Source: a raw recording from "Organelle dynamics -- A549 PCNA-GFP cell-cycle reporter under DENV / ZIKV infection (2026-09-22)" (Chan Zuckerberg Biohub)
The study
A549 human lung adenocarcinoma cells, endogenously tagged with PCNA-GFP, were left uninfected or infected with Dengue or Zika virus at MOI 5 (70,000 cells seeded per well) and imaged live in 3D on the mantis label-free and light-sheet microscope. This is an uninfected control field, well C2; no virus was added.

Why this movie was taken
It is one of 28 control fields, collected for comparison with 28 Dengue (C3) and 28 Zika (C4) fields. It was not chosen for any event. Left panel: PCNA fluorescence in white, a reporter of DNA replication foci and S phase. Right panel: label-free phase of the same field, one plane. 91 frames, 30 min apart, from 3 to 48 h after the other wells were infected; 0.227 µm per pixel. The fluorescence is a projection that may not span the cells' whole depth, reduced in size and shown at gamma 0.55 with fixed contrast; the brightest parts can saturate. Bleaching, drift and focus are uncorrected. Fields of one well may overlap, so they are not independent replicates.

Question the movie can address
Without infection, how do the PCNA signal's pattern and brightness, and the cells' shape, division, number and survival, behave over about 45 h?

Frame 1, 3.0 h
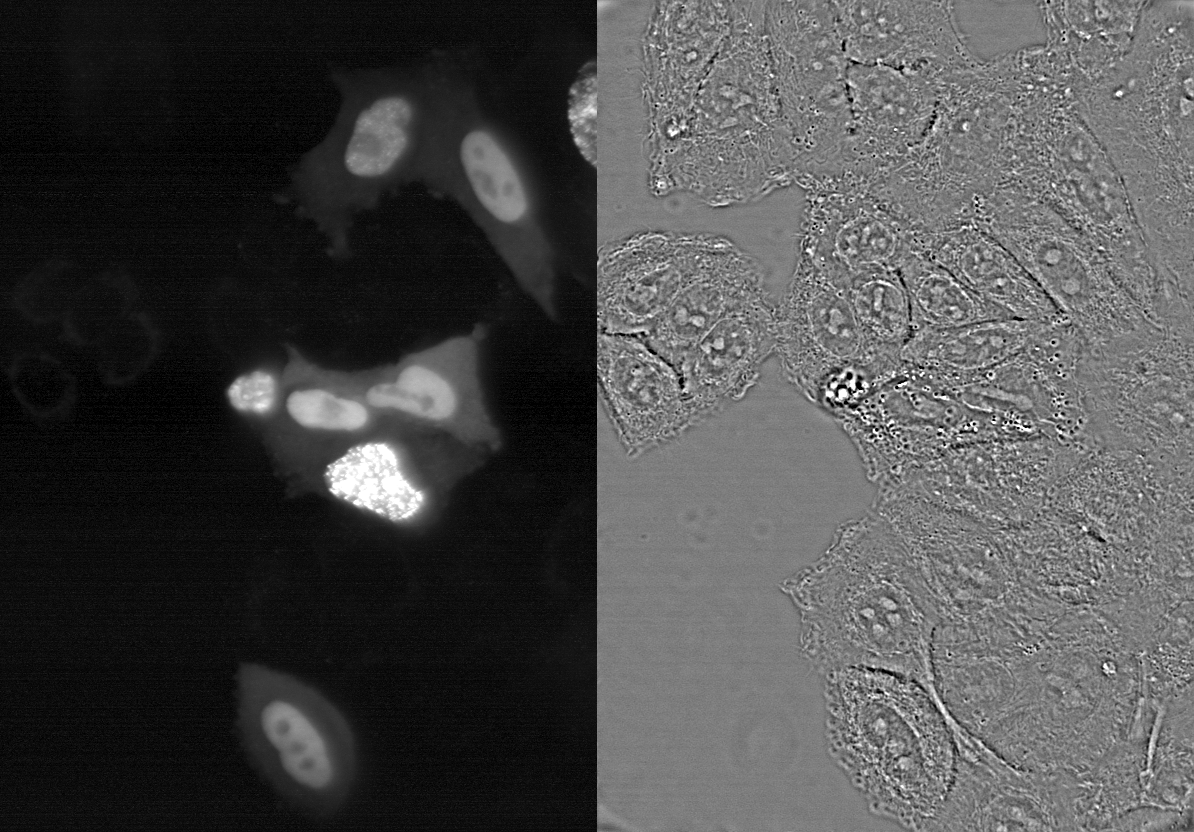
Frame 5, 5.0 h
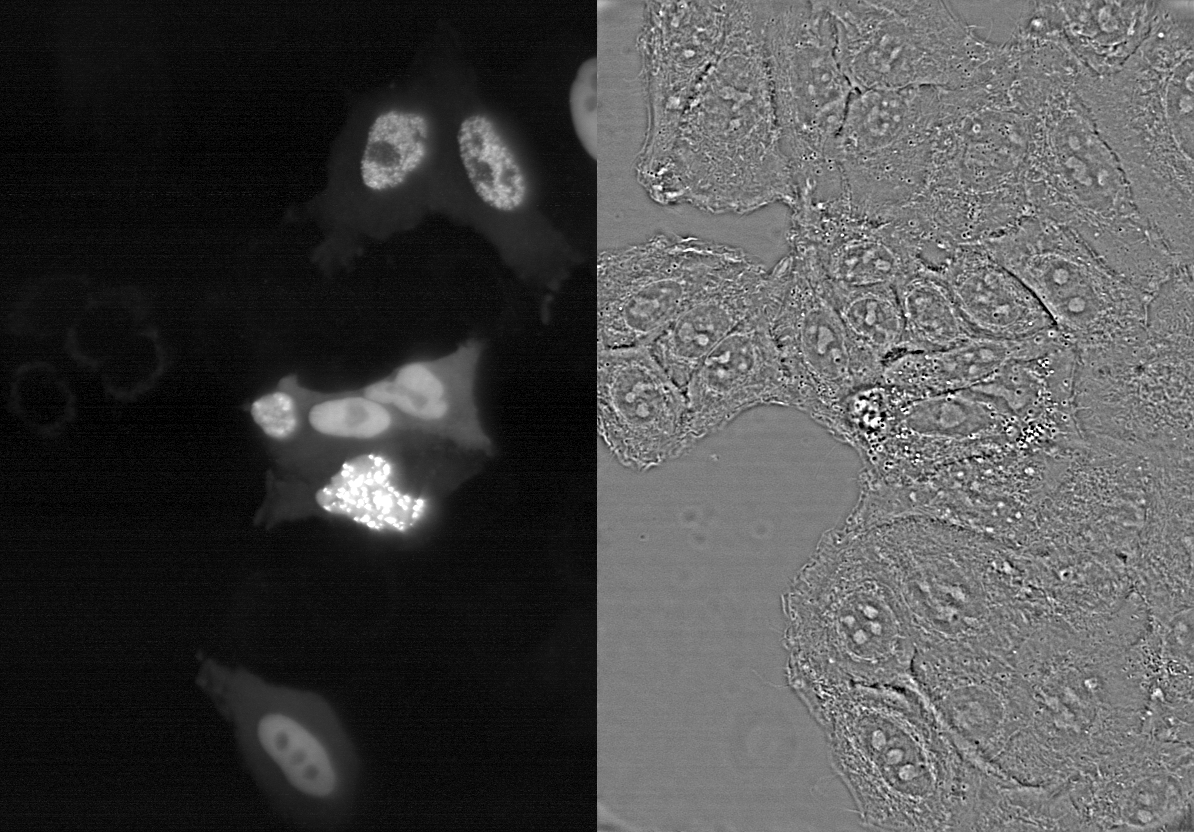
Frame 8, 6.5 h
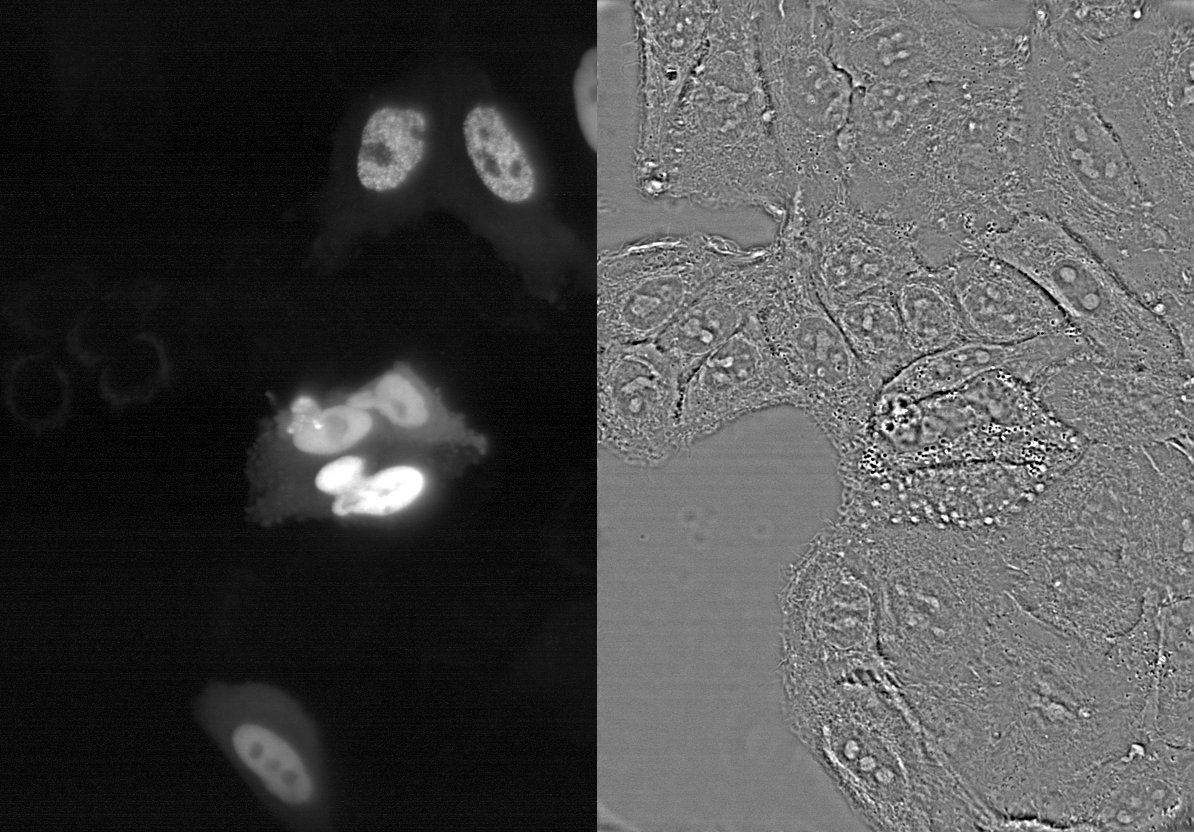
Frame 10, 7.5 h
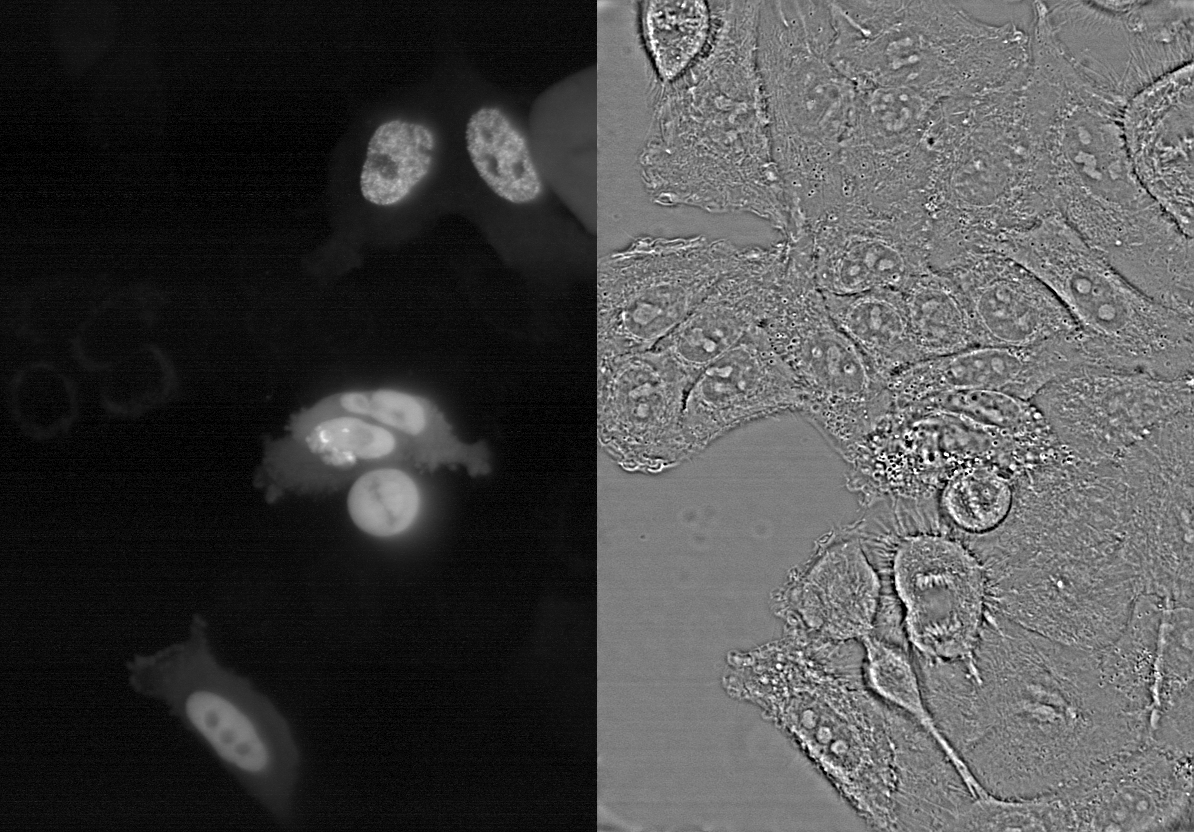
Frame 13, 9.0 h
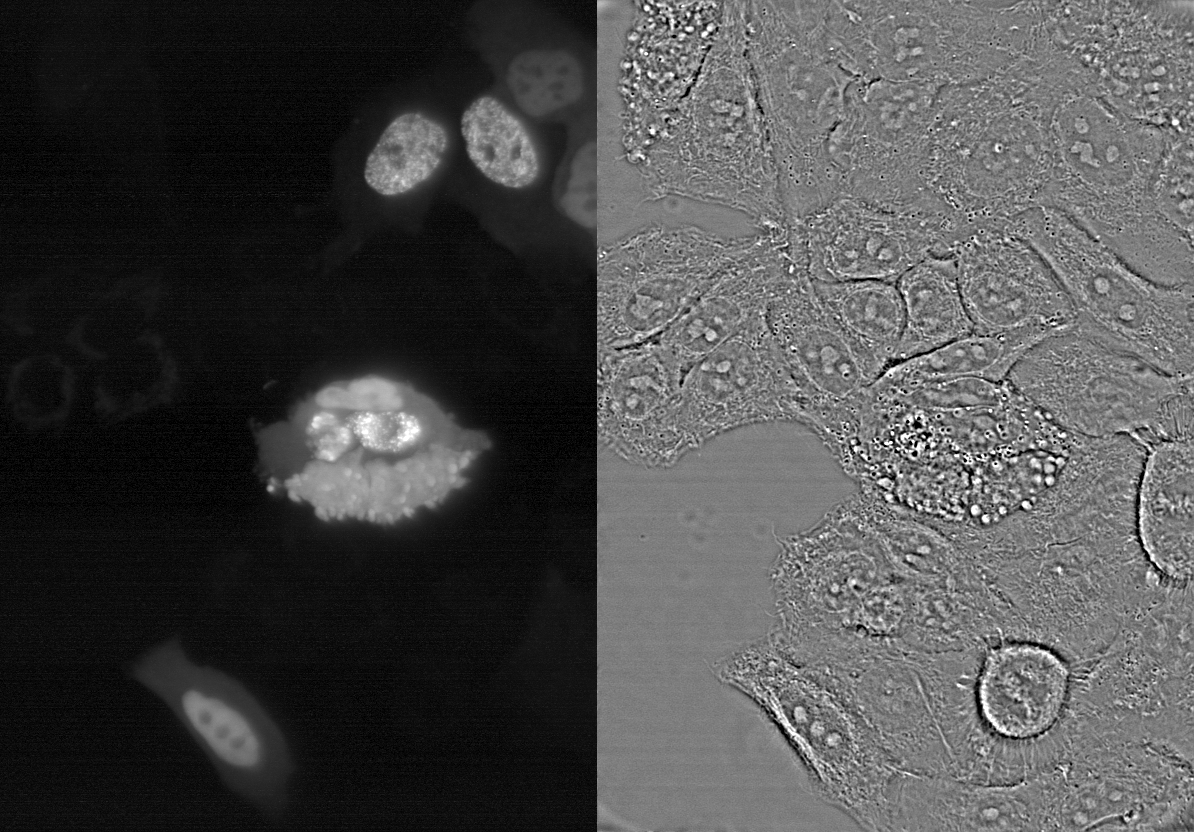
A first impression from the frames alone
The mother of the two daughters that died looked abnormal before it divided. Seen: before rounding, this cell had by far the most intense PCNA. At 6.5 h its G2 nucleus was split into two elongated bodies or very deep lobes, and phase showed many refractile vesicles across its territory. It formed one apparent chromosome bar at 7.5 h and split at 8.0 h. The daughters blebbed for hours, rebuilt several rounded PCNA bodies, never showed S-phase foci, and died about 21-24 h later within 3 h of each other. Inference: the cause may predate mitosis (a binucleate or polyploid mother, replication damage carried through a short G2, or too much tagged PCNA) rather than lie in a chance mitotic error. A549 is known to carry wild-type p53, so a G1 arrest followed by apoptosis is plausible. Correlated sister death is known elsewhere. The less examined point is that the mother may predict it. This is one lineage.

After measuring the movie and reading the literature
Odd-looking mother cell, two doomed daughters
In an untreated culture, one bright cell with a deeply notched nucleus divided into two daughters whose nuclei came in several pieces, showed no visible DNA copying and died about 21 and 24 hours later; only this 1 of 3 divisions by mothers with misshapen nuclei ended so, and the other two were followed for just 14 hours, so whether the mother's look predicts death is untested.

What cannot be tested comes first. Whether the mother's state predicts the deaths needs many divisions, 3D stacks and markers for chromosomes, damage and caspases; only one lineage and flat projections were available.

The lineage itself is real. A reporter cell finishes S phase at about 5.5 h, holds a deeply notched nucleus until 7 h, forms one metaphase bar at 7.5 h and splits by 8 h. Both daughters bleb, re-form several nuclear bodies each, show no S-phase foci by eye, and fragment at 29.5 and 32.5 h, 21.5 and 24.5 h after splitting.

The 'abnormal mother' is only partly so. Her nuclear mean is the highest among non-edge nuclei in five control movies (0.72-0.81, next 0.67) and is clipped. Against this, an edge cell in field 0080 also looks clipped, some other objects have larger summed signal, and at mitosis her total (1,429) lies between two neighbours (1,263 and 1,486). The split nucleus is a cleft mass with a bright neck, and its area is not enlarged. The 'vesicles' vanish within 30 min and look like blebs. G2, about 2 h, matches her neighbours.

Counts do not support prediction and cannot refute it. Of 3 mothers with irregular nuclei, 1 lost both daughters; the upper neighbour's pair and the field 0076 pair were alive, but at about 14 h only. The middle neighbour, with a compact nucleus, gave 2 lobed-nucleus daughters that entered S phase and lived at least 21 h, just short of the first death; the top-of-field cell's lobed daughters also replicated and lived to the end, about 26 h. In field 0095 a lobed daughter without visible foci was alive about 20 h after division. In about 8 followed divisions in four other fields, no sister pair died.

Projection could make one folded nucleus look like two, or hide a bridge; clipping exaggerates brightness; a shallow projection probably loses signal from rounded cells, which also weakens the mitotic comparison. None of these would create the division or the two fragmentations, which phase shows independently.

Best reading, about 45%: a defect shared through that division, perhaps in a fragile clone, since a bright dead body already lay beside the mother. A pre-mitotic cause is about 30%. Nearest opened paper: mother S-phase damage setting daughter arrest (PMC5364389); paired sister deaths are also known (PMC6299096; PMC6039982). What is left as new is one untreated example.

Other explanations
1. Pre-mitotic cause in the mother (replication damage, abnormal envelope, polyploidy), about 30%. For: cleft before division; sisters share the fate; a similar bright dead body already beside her at frame 1. Against: area not enlarged, G2 not short. Of 3 mothers with clearly irregular nuclei (this one; upper neighbour; budded one in field 0076), only 1 gave two dead daughters; but the other two pairs were followed about 14 h only, too short to exclude later death.
2. Too much tagged PCNA or light damage, about 10%. For: highest mean among non-edge nuclei. Against: mitotic total not exceptional; the clipped edge cell of field 0080 persists.
3. Local harm or crowding, about 10%. For: dead body, crowded cluster. Against: 2 of 2 middle daughters in the same cluster entered S phase about 9 and 11 h after division and were alive at frame 91, about 21 h.
4. Display artefact: explains part of the extreme brightness, not the lineage or deaths. About 5% left for causes not listed.

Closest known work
Nearest opened: PMC5364389 (passages opened): in unperturbed RPE1 cells, S-phase damage in the mother raises p21 in mother G2 and daughter G1, correlated between sisters, giving G1 arrest. Same: mother state sets a shared daughter fate. Differs: arrest rather than death, other cells, molecular reporters, no nuclear-shape predictor.
PMC6299096 (passages opened): HCT116 sister death times correlate under cisplatin (rho about 0.64, 93 pairs). Differs: drug-treated.
PMC6039982 (passages opened): tracked A549 under a toxin; sisters tend to die in the same way, and vacuoles of a mother appear passed to daughters. Differs: toxin, no PCNA.
PMC4506520 (abstract only): missegregation causes p53-mediated post-mitotic apoptosis, induced by inhibitors.
PMC11821534 (abstract only): prolonged mitosis causes G1 arrest; mitosis here was short.
PMC10359942 (abstract only): mothers pre-set daughter quiescence.
Left as new: only a single untreated A549 lineage with PCNA and nuclear shape seen before paired sister death.

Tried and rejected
An automatic foci index for the daughters was unreliable: empty windows for several frames, and one value against the reading (right daughter, frame 25: 0.092, as high as S-phase nuclei, probably from the abutting S-phase nucleus). Absence of foci therefore rests on the eye, in images where neighbours' foci are plain. Connected-component sums merged the cluster and were not used. First G2 segmentation of the middle and upper neighbours took in abutting bodies and was redone. Field 0080 cell F at frame 69 was post-mitotic and ignored. Needed and not run: 3D check of one or two nuclei and of anaphase, DNA content, and scoring of all 28 control fields.

